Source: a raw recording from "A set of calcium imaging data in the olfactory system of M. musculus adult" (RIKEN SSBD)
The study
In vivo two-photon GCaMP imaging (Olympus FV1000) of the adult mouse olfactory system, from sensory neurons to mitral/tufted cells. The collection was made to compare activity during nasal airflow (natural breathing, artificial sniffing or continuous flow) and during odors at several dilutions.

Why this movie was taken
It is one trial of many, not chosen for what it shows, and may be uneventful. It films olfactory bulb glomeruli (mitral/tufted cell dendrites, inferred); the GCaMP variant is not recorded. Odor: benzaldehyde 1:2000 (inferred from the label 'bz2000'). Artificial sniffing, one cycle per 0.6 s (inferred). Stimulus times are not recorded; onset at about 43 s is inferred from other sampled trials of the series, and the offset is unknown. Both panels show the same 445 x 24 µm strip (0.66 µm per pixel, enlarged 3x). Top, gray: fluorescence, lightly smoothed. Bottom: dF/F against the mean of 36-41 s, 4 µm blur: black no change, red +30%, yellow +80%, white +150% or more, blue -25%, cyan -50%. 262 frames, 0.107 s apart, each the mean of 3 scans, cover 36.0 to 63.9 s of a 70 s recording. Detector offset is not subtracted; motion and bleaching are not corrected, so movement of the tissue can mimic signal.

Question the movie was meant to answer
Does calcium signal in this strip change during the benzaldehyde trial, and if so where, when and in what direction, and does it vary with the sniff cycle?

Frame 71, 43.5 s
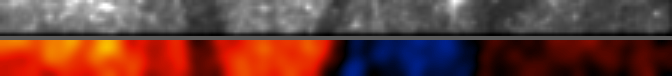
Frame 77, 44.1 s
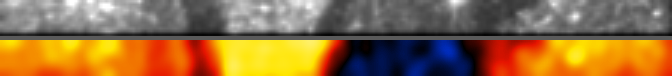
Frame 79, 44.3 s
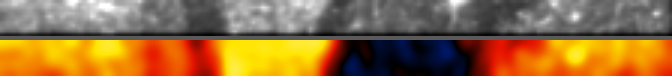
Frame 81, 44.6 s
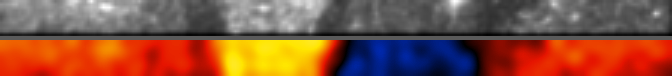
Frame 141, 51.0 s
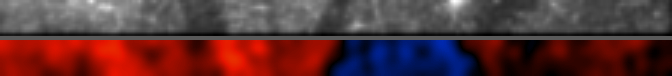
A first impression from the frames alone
Airflow-driven glomerulus is suppressed by benzaldehyde, and the suppression outlasts the strong excitation around it. Seen: this neuropil follows the 0.60 s sniff before odor. From 43.7 s it loses its peaks, with the swing roughly halved. Its mean deepens from about -5% to -9% by 49-51 s while its neighbours lose most of their first calcium load. The sign flips sharply at its borders. Inference: if neighbours' output drove the inhibition proportionally, suppression should weaken as they fade. Inhibition may instead saturate, be sustained by each sniff, or come from glomeruli outside the strip. Benzaldehyde might also reduce the mechanical or basal drive of these sensory axons. The half-size residual swing suggests a gain change as well as an offset.

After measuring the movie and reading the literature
Benzaldehyde quiets one airflow-driven glomerulus in a single trial
In one mouse trial, a patch of smell-processing tissue that normally pulses with each artificial sniff was dimmed and its pulses halved for the 12 seconds that benzaldehyde excited its neighbours, then it brightened above its starting level, whereas stronger airflow alone excited the same patch.

This is one patch in one odor trial; the tests that would show a cause (sensory-axon imaging, inhibition block, flow trace, blank odor, repeats) cannot be run here.

The patch between two excited territories behaves as one glomerulus about 80 um wide. Before odor it brightens and dims with every 0.600 s artificial sniff, by about 16%. When airflow alone is increased in the companion movie, the same patch is strongly excited, keeps sniff responses of about 20%, and undershoots to about -13% when the step ends. It is therefore airflow-responsive.

Benzaldehyde does the opposite. From about 43.6 s the patch loses its sniff peak. All 18 later odor cycles lie below baseline and all 18 swings are smaller than any before odor; mean about -10%, swing 8.4%. One early exception goes against a clean onset: at 43.9-44.0 s the signal briefly returns to its expected waveform. Peaks fall more than troughs and the swing stays reduced after dividing by the mean, so gain and offset both change. Near 55.6 s the suppression ends with the neighbours' excitation, and 11 of 12 later cycles overshoot.

Motion is too small to explain this and bleaching cannot rebound. Averaging three scans, a 4 um blur and unsubtracted offset alter amplitude and smear borders by a few micrometres; they cannot invert the sign across an 80 um patch. The excerpt ends at 63.9 s, so the rebound's end is unseen.

The stronger claims need trimming. The suppression does not steadily deepen: it dips near 50-51 s and returns, with no significant trend, and the right of the patch shows no deepening. It outlasts only the first large load. While neighbours fall from 38% to 16%, depth goes from -8.4 to -9.7%; strict proportionality predicts a slope of -0.22, and the measured slope is +0.056 +/- 0.048. Yet a 5.6% light leak accounts for the apparent deepening, and a 15% leak leaves partial tracking of neighbours. Leak was not measured independently.

So simple proportional inhibition from visible neighbours is disfavoured; saturated, partial or unseen inhibition is not. I lean, weakly, to reduced excitatory drive: mean and swing fall together much as after an airflow step, and published dual-colour imaging found mitral/tufted suppression usually with reduced glutamate (PMC8059884). A small airflow drop during odor remains possible.

Odor suppression of ongoing glomerular activity is known, and whether excitation predicts its depth is debated. The likely source paper could not be opened. New here is one clean example with an airflow contrast.

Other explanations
1. Inhibition from other glomeruli, saturated, partial, or from glomeruli outside the strip: about 35%. For: same onset and offset as the neighbours; PMC11908152 finds suppression scaling sigmoidally with excitation across concentrations. Against: strictly proportional tracking is not seen (slope +0.056 +/- 0.048 against -0.22 expected). But with a light leak of 0.15 the corrected depth does weaken as neighbours fade (-14.1 to -12.1%, slope -0.094, p=0.036, not corrected for serial correlation), although still far from proportional. Calcium load is also not spiking.
2. Odor delivery slightly lowers nasal airflow: about 10%. For: roughly a mirror image of the airflow step (drop then rebound; rise then undershoot). Against: the neighbouring airflow-driven glomerulus is excited and dips afterwards, but it may be odor-tuned.
3. Neighbour glow explains the apparent deepening: plausible. A leak of 0.056 flattens the slope to zero; fits give 0.06-0.15, but these assume the true suppression is constant or sinusoidal, so leak is not independently measured. It can hide a negative signal but not create one.
4. Bleaching, motion, focus: under 5%. Recovery above baseline in 11 of 12 cycles, small drift. Slow axial drift is not excluded.
5. Full silencing floor: unlikely, since swing persists and the airflow after-phase reaches -13% to -15%.

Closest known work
Nearest: PMC8059884 (passages read). Odor-suppressed mitral/tufted calcium signals in glomeruli in anesthetized mice with artificial inhalation and in awake mice, usually with reduced glutamate; receptor inhibition, adaptation or external tufted inhibition offered as causes. Same: suppression of ongoing activity. Left as new, in one trial: the suppressed glomerulus is shown to be airflow-excited, its sniff swing halves, and depth does not scale with visible neighbours; none found in the passages read.
PMC11908152 (passages read): mitral/tufted glomeruli, odors including benzaldehyde; suppression scales with excitation across concentrations, and it cites Economo 2016 as finding excitation poorly predictive of suppression depth. Differs: window amplitudes, not a within-trial course.
PMC6597857 (passages read): rare inhalation-linked suppression with artificial inhalation.
PMC13116878 (passages read): basal glomerular activity driven partly by airflow allows graded decreases to odors.
PMC7335155 (passages read): antagonism and inhibitory responses in sensory neurons; cites Inagaki 2020 on widespread inhibition.
PMC6474342 (Economo 2016) and PMC7406285: tried, not in the open collection.

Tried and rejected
Steady deepening: rejected (slope p=0.39; partial recovery after 51.5 s; none on the right of the patch). Strictly proportional tracking of neighbours: rejected in this trial at leaks of 0 to 0.15, but partial tracking is not excluded at the highest leak. My earlier statement that depth is independent of neighbours: narrowed, because it depends on the assumed leak. Column-wise match between pre-odor swing and suppression (r=-0.89): not used, because edge columns mixing with neighbours can produce it. Motion, bleaching, repeated frames: rejected. A guessed id (PMC7444432) was an unrelated paper.

